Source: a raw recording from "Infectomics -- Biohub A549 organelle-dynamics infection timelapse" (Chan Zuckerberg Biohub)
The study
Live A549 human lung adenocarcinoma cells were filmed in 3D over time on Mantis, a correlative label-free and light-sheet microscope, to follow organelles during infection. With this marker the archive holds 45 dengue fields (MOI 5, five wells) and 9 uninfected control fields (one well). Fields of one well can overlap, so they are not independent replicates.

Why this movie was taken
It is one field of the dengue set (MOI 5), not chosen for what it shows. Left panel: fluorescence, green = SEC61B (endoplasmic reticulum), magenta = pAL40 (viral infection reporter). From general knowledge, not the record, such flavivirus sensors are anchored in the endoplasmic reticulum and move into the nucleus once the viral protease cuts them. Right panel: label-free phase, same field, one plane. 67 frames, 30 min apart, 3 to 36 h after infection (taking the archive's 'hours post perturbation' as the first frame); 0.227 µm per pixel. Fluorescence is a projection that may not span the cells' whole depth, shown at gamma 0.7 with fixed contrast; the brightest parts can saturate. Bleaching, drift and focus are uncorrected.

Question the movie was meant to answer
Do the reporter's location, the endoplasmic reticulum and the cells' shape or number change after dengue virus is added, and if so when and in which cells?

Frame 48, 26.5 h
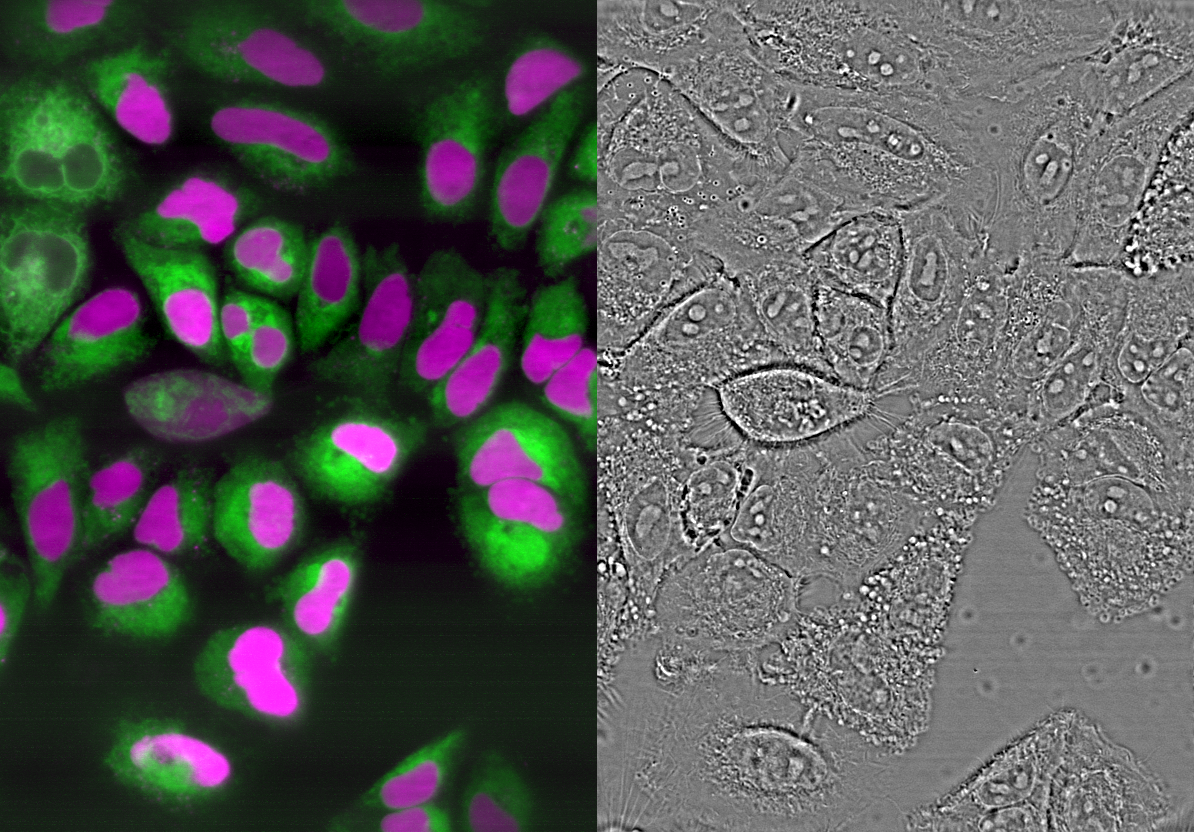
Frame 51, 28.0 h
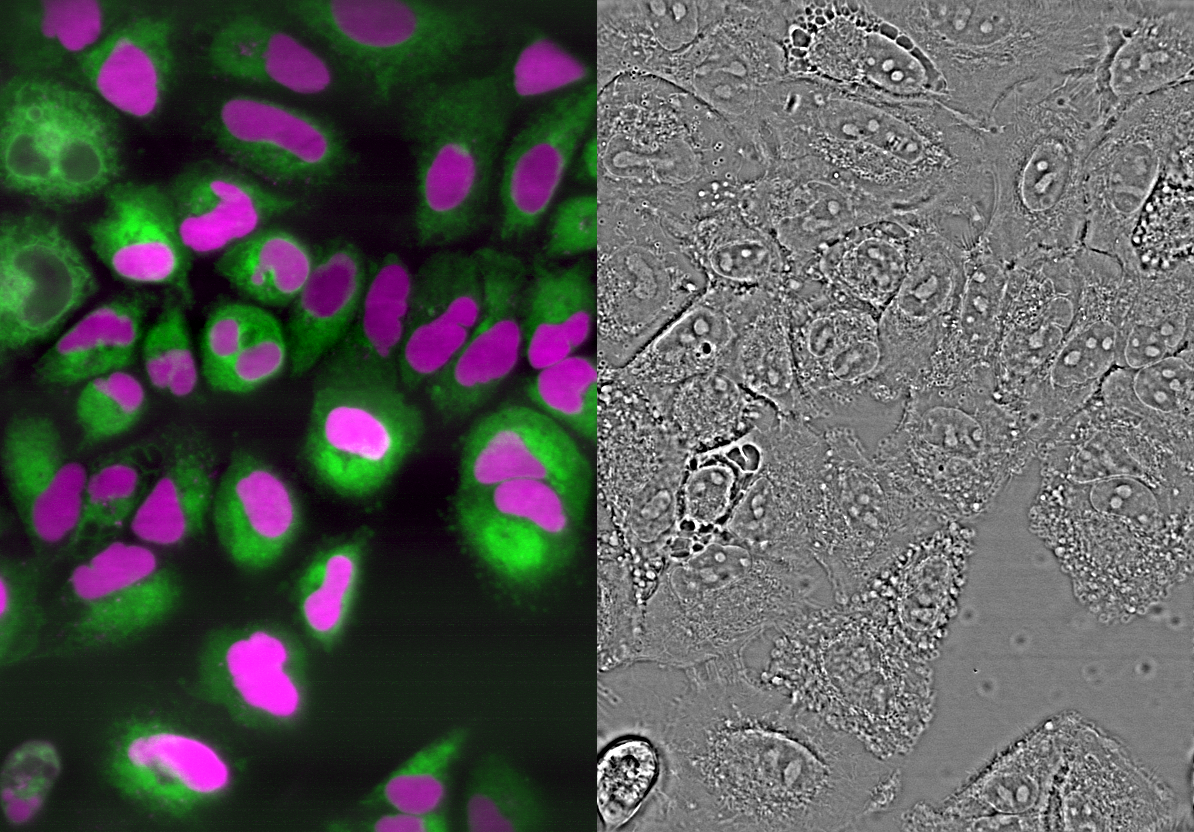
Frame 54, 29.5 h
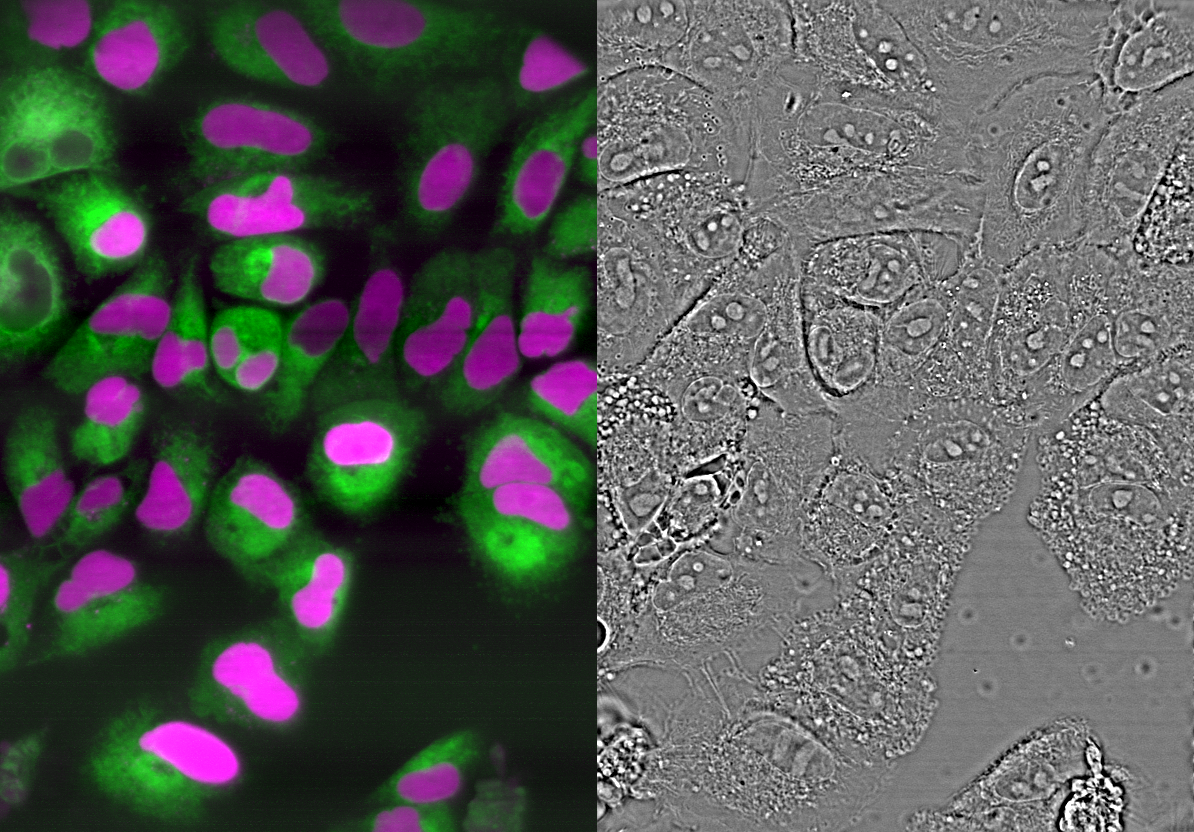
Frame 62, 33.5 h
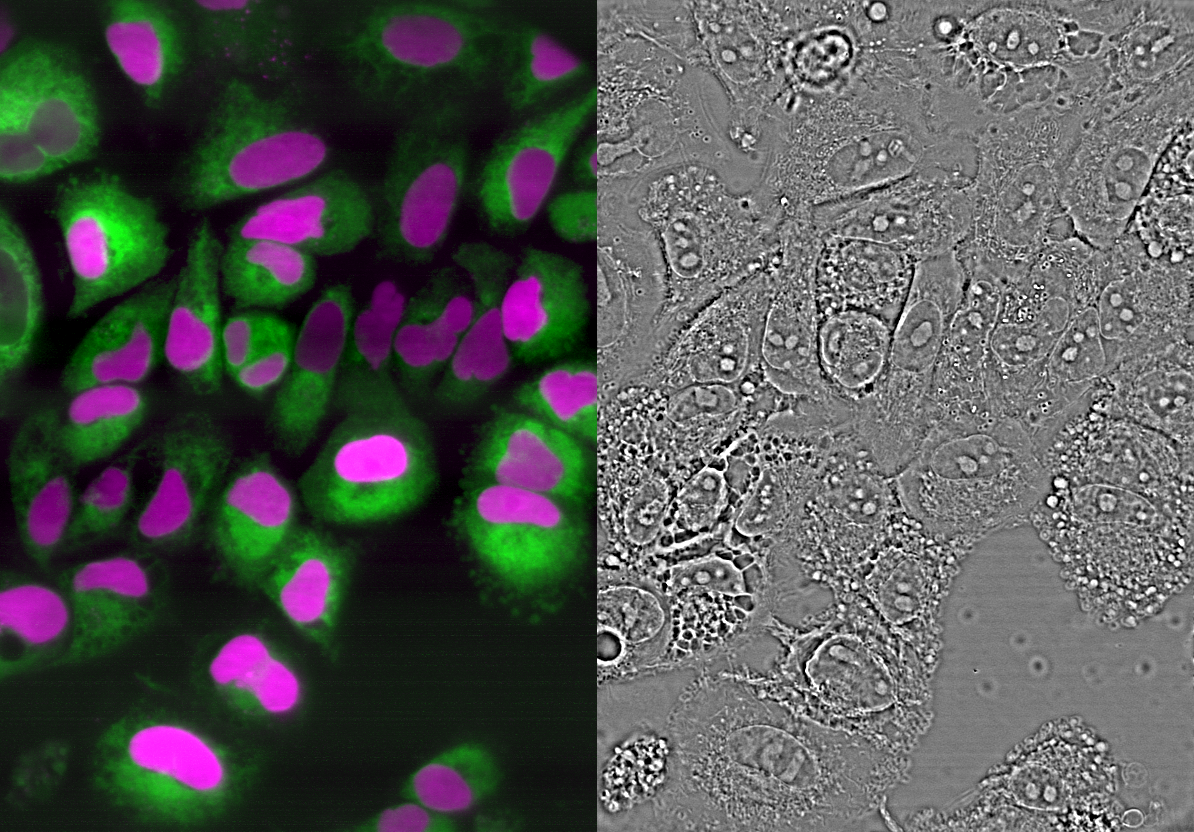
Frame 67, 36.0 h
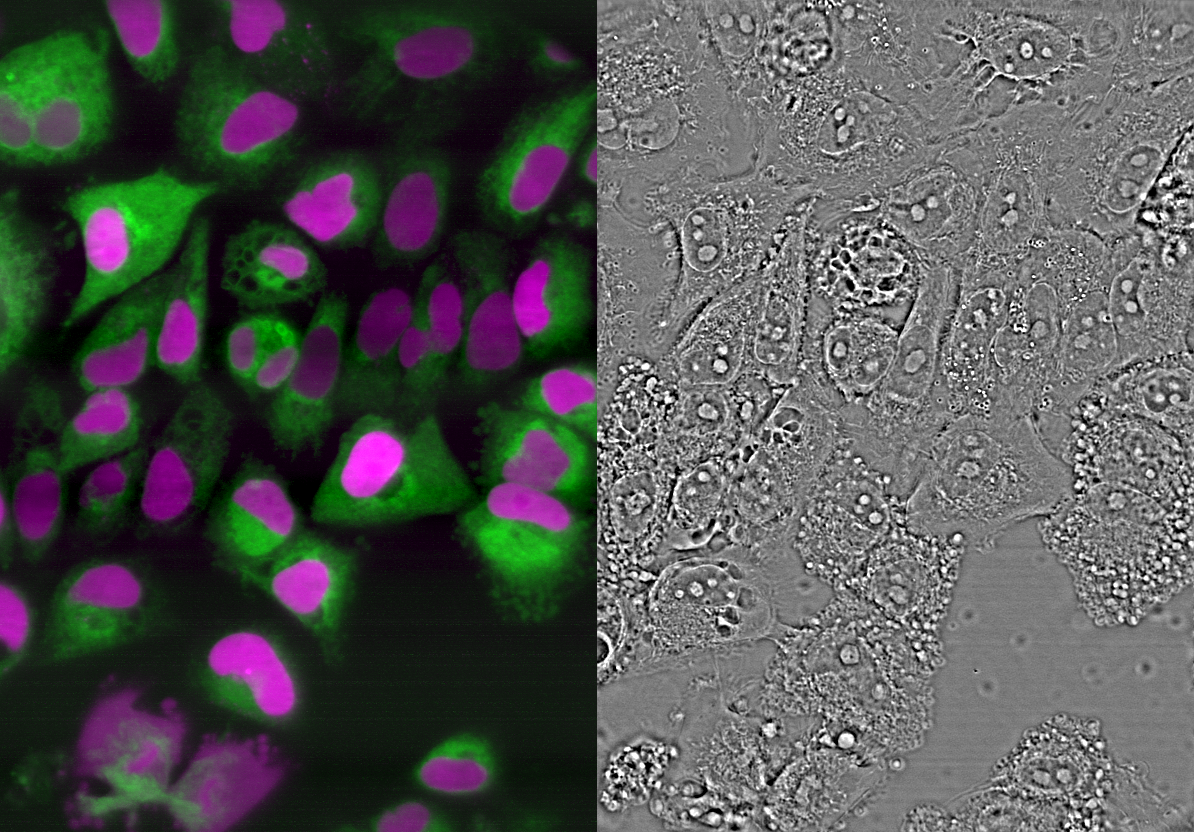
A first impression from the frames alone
A single ER-bounded void precedes a SEC61B honeycomb by about five hours. By 36 h this cell's SEC61B forms walls around many round dark voids and its nucleus looks small and squeezed. The close-ups at 29.0-29.5 h already show one small dark void ringed by bright ER beside the nucleus, well before the voids multiply from about 34 h. The notes date the change only from 34.5 h. A focal start in the juxtanuclear ER followed by spreading would fit ER-derived, paraptosis-like vacuoles, as reported for Zika, more than peripheral macropinosomes. The early void could instead be the centrosome/Golgi region and unrelated. The cell also comes from one of the two lineages with the highest initial SEC61B, so tagged-protein overload is a rival cause.

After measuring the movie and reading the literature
Early ER hole probably not the vacuoles' seed
In one dengue-infected cell, a small hole in the bright endoplasmic reticulum beside the nucleus stays small while many fluid-looking vacuoles open mostly elsewhere in the cell hours later, so it is probably not where they start.

What could decide this, a 3D stack with ER-lumen, Golgi/centrosome and fluid markers, is not available. The measured claim rests on one cell.

The first reader noticed two real things in the upper daughter of the central cell: a small dark hole in bright endoplasmic reticulum (ER) beside the nucleus at 29 h, and a honeycomb of vacuoles at 36 h. Does the first become the second? Probably not.

The honeycomb is genuine, because SEC61B and phase agree. Phase-dark objects number two or fewer until 33.5 h, then 15 at 34.0 h and 22 at 35.5 h. The nucleus shrinks from 110 to 64 µm² between 34.5 and 36 h.

The hole behaves differently. At 27.5-28.0 h, soon after division, the dark spot is partly a lobe of nucleus. From 28.5 to 36 h it stays 1.4-3.2 µm wide in 16 of 16 frames. Nothing phase-dark lies within 2.5 µm before 34 h; after that at most 3.8% of pixels there are dark, against 11-16% elsewhere. Vacuole distances from it are close to random (ranks 0.67 falling to 0.46). Some vacuoles do come within 2 µm, and the rim is incomplete in three frames, so one continuous hole is not proven.

Other cells, judged by eye, are mixed. One binucleate cell in the same field keeps a similar hole from frame 40 to 67 without a SEC61B honeycomb. Two vacuolated cells in well B4 keep a bright ER cluster in their midst. Against this, one A4 and one B4 cell show a hollow or dim patch before their vacuoles, so a link in time is not excluded. No honeycomb was seen in sampled frames of two uninfected fields from one well.

Could the data form produce this? The fluorescence is a projection: ER above or below can fill a true cavity, so the hole's SEC61B level (0.96-2.3 times cytoplasm) says little, and a tilt of the cluster could make or hide a hole. Phase is a single plane and could miss a cavity elsewhere in depth. Frames are 30 min apart. The honeycomb, seen in both channels, is not such an artefact.

The likely identity, inferred, is the centre of a juxtanuclear ER cluster. Perinuclear ER clusters are reported in live Zika-infected cells (PMC10754076) and late paraptosis-like vacuolation in Zika-infected myoblasts (PMC7508361). The record names no paper. Vacuole origin, viral cause and mechanism are untested. The order in time is real; the causal reading is not supported.

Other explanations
1) Focal ER vacuole that seeds the honeycomb (first reader): for, it comes earlier, is ER-rimmed, and similar patches precede vacuoles in 1 A4 and 1 B4 cell; against, no growth, not phase-dark, no spread from it in the 1 cell measured, and similar holes without honeycomb. About 0.1.
2) Nuclear lobe or fold: for, reporter-filled lobe at 27.5-28.0 h; against, reporter in the hole at 29.0 h is 11, against 9 in cytoplasm and 123 in nucleus. At 30.0 and 32.0 h it is 34 and 22, so nuclear edge or blur enters the point then. About 0.1.
3) Vacuole origin, swollen ER or macropinosomes/endolysosomes: undecided; walls of SEC61B fit both, and no lumen marker or tracer exists.
4) SEC61B overload: not tested cell by cell. This cell does come from a bright lineage; by eye the honeycombed A4 cell is not among the brightest and bright A2 control cells show no honeycomb.
5) Dying cell: nuclear shrinkage and a fall in median cytoplasmic SEC61B from 62 to 30 units (33.5-36 h) fit decline, but the movie ends first. The B4 upper-right cell looks largely free of vacuoles by frame 58, though it was not tracked frame by frame.

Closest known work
Nearest opened: PMC10754076 (passages), live imaging of ER gathering into bright perinuclear clusters in Zika infection, with viral NS proteins stained there. Same: bright juxtanuclear ER cluster in a flavivirus-infected cell. Differs: Zika, another ER marker; passages read mention neither a hollow centre nor a later honeycomb.
PMC7508361 (opened in passages): Zika-infected human myoblasts show strong vacuolation called paraptosis-like. Same: late vacuoles in a flavivirus infection. Differs: Zika, fixed cells for electron microscopy, no onset site. It cites Monel 2017 (PMC5470047), not in the collection.
PMC9555206 (not opened): Zika-induced vacuoles as a paraptosis sign. PMC4329815 (not opened): macropinosome-derived vacuoles, the rival origin.
Left as new: only the timing and position of vacuoles relative to the ER cluster, measured in one dengue-infected cell.

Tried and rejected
Automatic void detectors were confused by neighbouring cells or picked points off the hole in several frames; only the distant-void counts of a check are used, and hole measurements come from a check, with outlines and search positions set by hand. A field-wide phase-dark cluster score was 0 in both controls at 12 sampled frames and above 0 in all four dengue fields, but mostly small and intermittent (A4 12 at frame 67; main 6 and 7 at frames 62 and 65; B4 6 at frame 40; B3 3 at frame 50). It missed honeycombs visible by eye in B4 at later frames, so zeros in controls are weak evidence. My earlier wording that vacuoles start in the outer cytoplasm is withdrawn: at 34.0 h most are away from the hole, but one is 1.5 µm from it. The lower sister's bright SEC61B rings from about 32 h were not pursued.

